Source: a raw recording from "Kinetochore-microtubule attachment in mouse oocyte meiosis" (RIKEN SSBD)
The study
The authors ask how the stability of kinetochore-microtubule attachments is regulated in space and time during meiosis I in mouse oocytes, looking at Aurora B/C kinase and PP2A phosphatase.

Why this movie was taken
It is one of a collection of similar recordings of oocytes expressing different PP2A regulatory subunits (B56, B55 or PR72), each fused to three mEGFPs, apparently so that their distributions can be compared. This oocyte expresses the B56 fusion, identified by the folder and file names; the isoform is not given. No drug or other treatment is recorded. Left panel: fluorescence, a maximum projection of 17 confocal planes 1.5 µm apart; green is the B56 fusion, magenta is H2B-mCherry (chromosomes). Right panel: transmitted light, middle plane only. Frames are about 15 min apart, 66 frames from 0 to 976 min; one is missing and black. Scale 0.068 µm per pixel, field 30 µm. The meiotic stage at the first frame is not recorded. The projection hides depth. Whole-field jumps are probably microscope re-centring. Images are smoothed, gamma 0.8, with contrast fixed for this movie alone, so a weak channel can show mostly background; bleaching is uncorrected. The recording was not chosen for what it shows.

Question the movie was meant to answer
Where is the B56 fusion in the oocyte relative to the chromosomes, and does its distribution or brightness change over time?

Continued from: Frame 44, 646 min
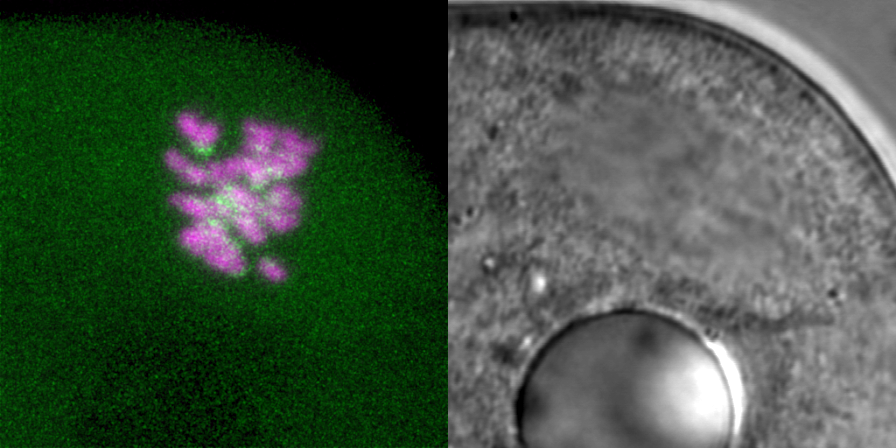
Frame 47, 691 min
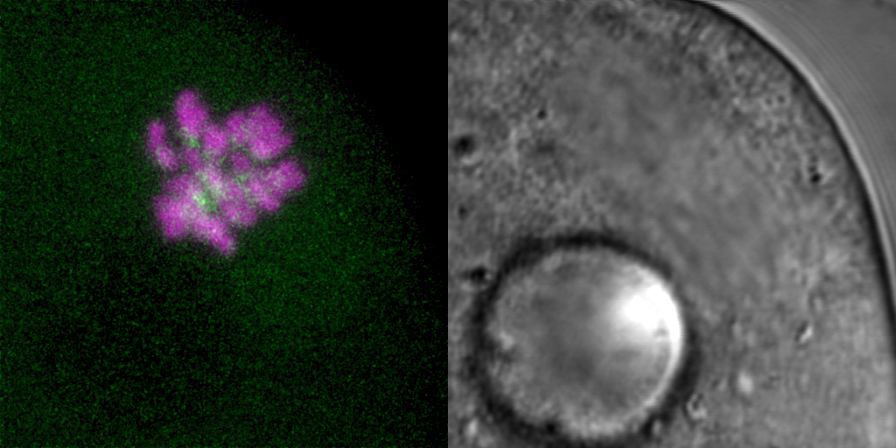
The oocyte holds its dyads in a rosette, with B56-rich ends facing inward and arms pointing out, rather than separating them. The radial pattern emerges by 661 min, surrounds a small chromatin-poor centre at 676, and becomes more crowded by 691. The array stays about 11 µm across, the small outlying body at its edge joins the others by 661, and the protruding dyad on another flank is less exposed by 691. This fits a metaphase II plate turned toward the viewer, supporting the rotation suspected at 646. However, faint streaks still lie in the image plane, so a tilted spindle or a looser prometaphase arrangement remains possible. No anaphase is evident.

B56 stays concentrated between the inward-facing ends, and the protruding dyad keeps an inner focus through 676. Diffuse B56 falls by about half at 691 while more than 20 foci remain, so greater overall brightness cannot explain them. H2B dims in the same frame, which points to changed depth or weaker excitation and not to loss of B56. This strengthens the centromere reading, where PP2A-B56 could protect cohesion or stabilise attachments.

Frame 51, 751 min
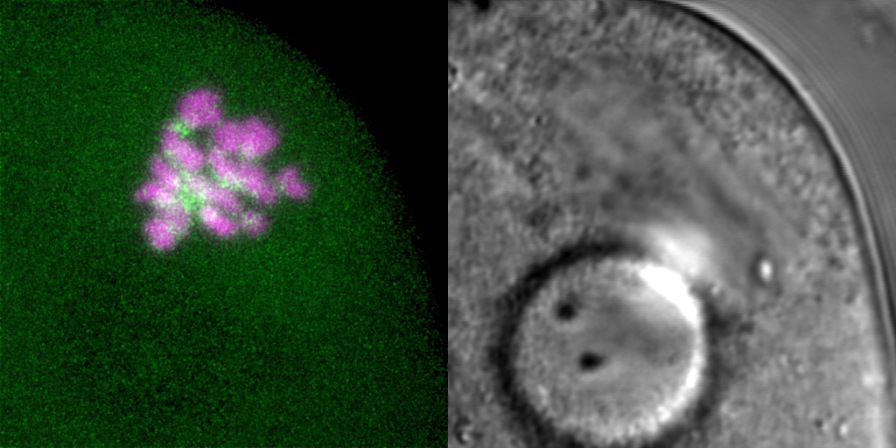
The oocyte is still rearranging its dyads, not holding a settled metaphase II plate. The rosette opens by 706 min, and by 721-736 about 20 bodies lie in oblique, roughly parallel rows. By 751 the rows crowd again and one dyad projects from the cortex-facing side, while the array stays about 11 µm across. Clearer streaks in transmitted light run nearly parallel to many dyads; if they are spindle microtubules, the spindle axis lies largely in view. My end-on plate reading at 691 min is therefore less likely than a tilted or loosely aligned prometaphase-like array, perhaps with dyads still adjusting attachments. No chromatin sets part, so there is no sign of anaphase.

B56 persists in the gaps between neighbouring dyads, strongest centrally at 736-751 and beside the outermost dyad on one flank, consistent with clustered centromeres. Diffuse B56 rebounds by 721 and stays high, so bleaching cannot alone explain its earlier fall; changing depth is likelier. That rise prevents me from calling the brighter foci new recruitment.

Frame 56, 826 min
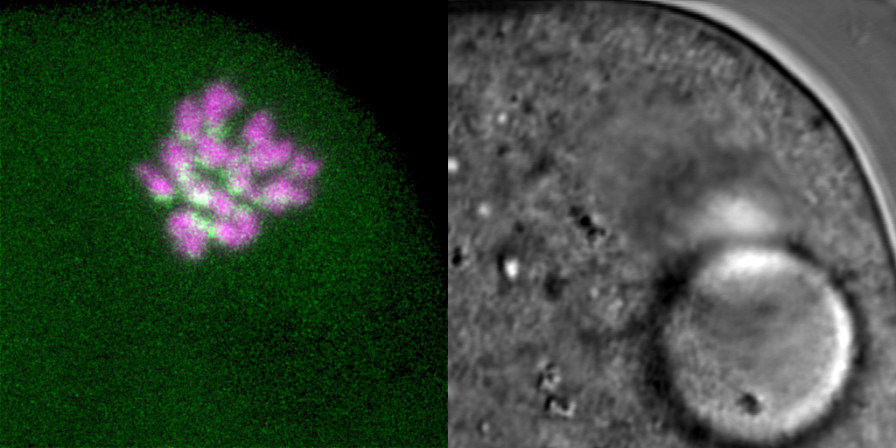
The oocyte keeps its dyads in one clustered, still shifting array rather than tightening them into a metaphase II plate. The projecting dyad is drawn in by 766 min, then the array loosens from about 11 to 12 µm across by 796, with bare gaps opening between neighbours. It crowds slightly at 811 and remains open at 826, many arms pointing outward. Such reversible shifts fit a live, incompletely aligned or tilted spindle; no sets part, so anaphase has not begun.

B56 persists between inward-facing dyad ends as these gaps open, making several separate foci easier to see at 796 and 826. Its association with chromosome ends therefore supports the centromere reading, while its diffuse level changes little.

A smooth 13 µm body travels about 10 µm past the spindle region toward one cortical side, and a patch of lower diffuse B56 moves with it, suggesting that it excludes or shades cytoplasm. It is probably oil left by microinjection, perhaps carried by cytoplasmic flow; a vacuole or overlying polar body is possible.

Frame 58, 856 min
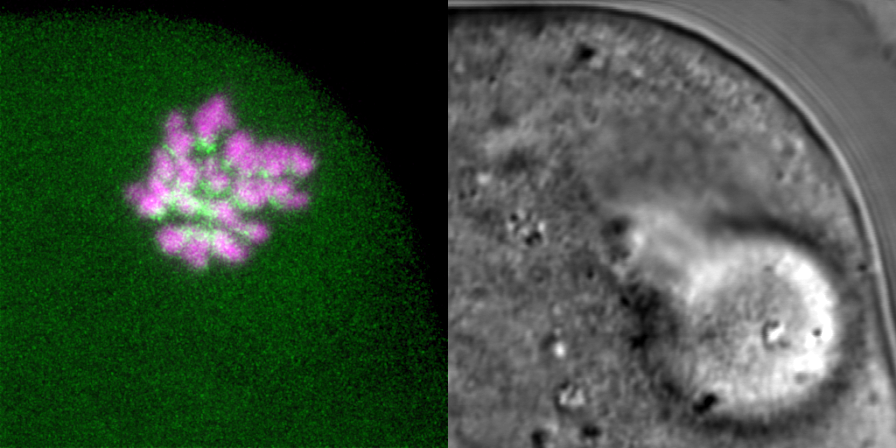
The oocyte keeps its dyads in one clustered array that is still exchanging neighbours, so it remains between prometaphase II and a settled plate. The cortex-facing flank closes into a compact row at 841 min, then reopens by 856 into two rows pointing outward. Dyads on the opposite flank, toward the cell interior, form a short row across a narrow gap. The array stays about 12 µm across and this row is only a small part of the chromatin, so the gap is not evidence of anaphase.

B56 still lies on the inner sides of these rows, by 856 as bands along the gaps. One compact focus between dyads at the array's edge brightens by 841 and persists, without a comparable diffuse rise. Several clustered centromeres probably contribute; projection overlap could also brighten it.

The smooth body blurs as cytoplasmic granules become visible across it, and its diffuse-B56 shadow weakens. It has probably left the focal plane, fitting a displaced droplet rather than dissolution.

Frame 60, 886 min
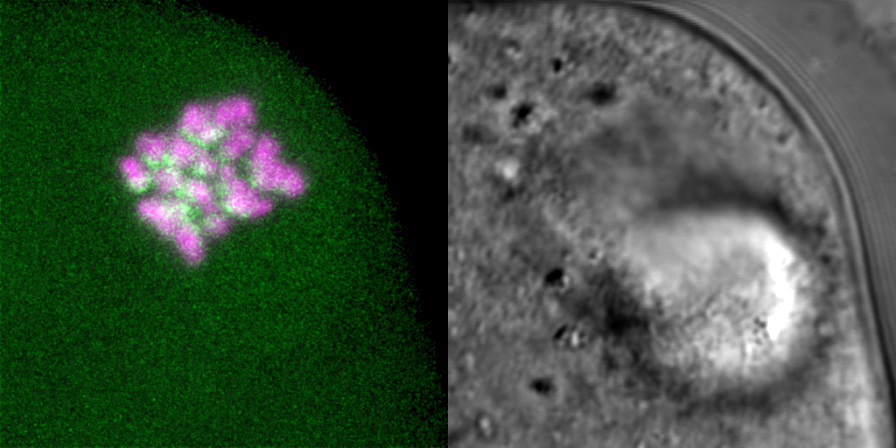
The oocyte draws the separated row of dyads back into its main array, which supports my view that the gap at 856 min was not anaphase. The gap narrows by 871 min and is gone by 886, when the interior flank has become a tapered group with one dyad pointing away from it. Dyads at the opposite edge also regroup side by side, so the outline becomes roughly diamond-shaped while its span stays about 12 µm. The oocyte is therefore still rearranging dyads, probably through spindle forces or rotation of a tilted spindle, without forming a clear plate.

B56 moves with this reorganisation: its bands give way to many short foci in the gaps throughout the array, including one on the inner side of a flank dyad. The compact edge focus persists at 871 min, then looks weaker and overlaps chromatin by 886. Diffuse B56 barely changes, so its local pattern probably reflects centromeres being redistributed or viewed differently, rather than B56 being gained or lost overall.

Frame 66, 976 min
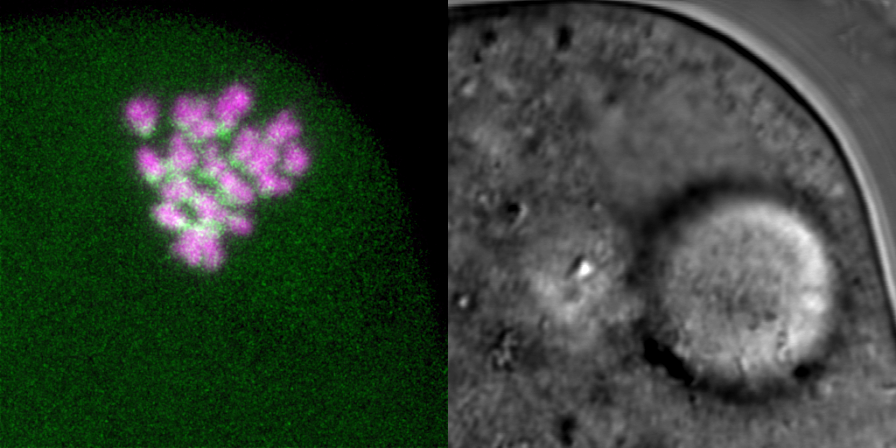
The oocyte ends the recording in a prometaphase II-like state, still shuffling dyads about nine hours after it appeared to enter meiosis II. A gap opens into the cortex-facing flank by 916 min, deepens at 931 and mostly closes by 961; by 976 the array is triangular, about 12 µm across, with one dyad detached at a corner. No two sets part, so anaphase II is not seen. Mouse eggs normally wait at metaphase II, and their attachments are reported to become stable by the end of prometaphase II (PMC6680117), so continued shuffling is unexpected. Incomplete attachment, imaging stress or a tilted spindle could explain it. Excess B56 is less likely to be the sole cause, because an oocyte expressing PR72 instead ends with a similarly loose array, about 10-14 µm across.

B56 stays at inward-facing dyad ends, including the detached dyad's. A bright focus marks the gap's edge from 916 min and weakens by 976. Diffuse B56 falls at 976 as the illumination dims, while most foci remain, supporting centromeric enrichment, stronger here than in meiosis I, although brightness is not corrected for depth or expression.

The smooth body regains a sharp, round outline, about 11 µm wide, confirming it had not dissolved.

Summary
After its germinal vesicle breaks down (by 15 min), the oocyte condenses chromatin into separate bivalents (90-120 min). It moves them individually (to 150 min), then gathers and orients them in prometaphase I (165-330 min), probably on a spindle turning bipolar. Aurora B/C is known to release faulty kinetochore attachments while PP2A-B56 favours stable ones; here neither attachments nor microtubules are labelled.

Anaphase I falls between 330 and 345 min: the H2B signal in view halves, and a B56 ring lies midway between the retained chromosomes and a trace of H2B at the field's edge, about 13 µm from each. This places the ring at the spindle midzone.

The retained chromatin clumps by 360 min and resolves into probable dyads by 450 min, with likely polar-body chromatin outside the cortex. The dyads form a plate-like band, about 8 µm deep, at 631 min but do not keep it. Until 976 min they rearrange without entering anaphase II, while B56 sits between their facing ends.

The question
B56 has three main locations. It is mostly diffuse, is lower in the intact nucleus, and briefly fills the former nuclear area at 15 min. Foci appear at bivalent margins from about 165 min, number about 19 by 225 and about 30 by 255-300, many at bivalent tips, probably kinetochores or centromeres. Sampled oocytes expressing B55 or PR72 lack such foci before anaphase, and two other B56 oocytes show only a few weaker ones, so the clear pattern here may depend on expression or contrast. At 345 min the tip foci vanish and B56 is brightest in the chromatin-free midzone ring; a compact plate persists near the presumed midbody to 480 min. Foci return on chromosomes from 420 min and reach about 30-40 by 616-976 min, between inward-facing ends.

Frame-to-frame changes in diffuse brightness mostly follow the transmitted light, so they are probably illumination. Compared at equal transmitted light, diffuse B56 near the chromosomes is still about 2.5 times higher late in the movie than before anaphase, through continued expression or a shallower position. No centromere marker confirms the site of the foci.

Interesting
B56 leaves the kinetochore region and appears at the midzone within one 15 min interval. A shared recruiter switch is plausible: BubR1 and shugoshin before anaphase, then KIF4A at the central spindle (PMC12357305), perhaps opposing Aurora B/C there. Another B56 oocyte shows beads between separating sets, although a second did not show a clear ring. I am confident of the midzone location, less of the recruiter. Imaging B56 with tubulin, PRC1 and KIF4A every 1-2 min, and B56 mutated in its LxxIxE-binding pocket, would test this.

B56 looks stronger at dyad ends than at bivalent tips. Meiosis II centromeres may recruit more PP2A through shugoshin or BubR1, or clustering and rising expression may exaggerate it. Confidence is moderate; endogenous B56 should be measured against a centromere marker, with and without shugoshin or BubR1 binding.

The dyads remain unsettled for about nine hours. Excess B56 might disturb attachments, but a PR72 oocyte also ends with a loose array, so imaging stress, the large droplet-like body or a tilted spindle are at least as likely. Confidence in any cause is low. Compare uninjected, mEGFP-only and PP2A-binding-mutant B56 oocytes, staining spindles and cold-stable microtubules.

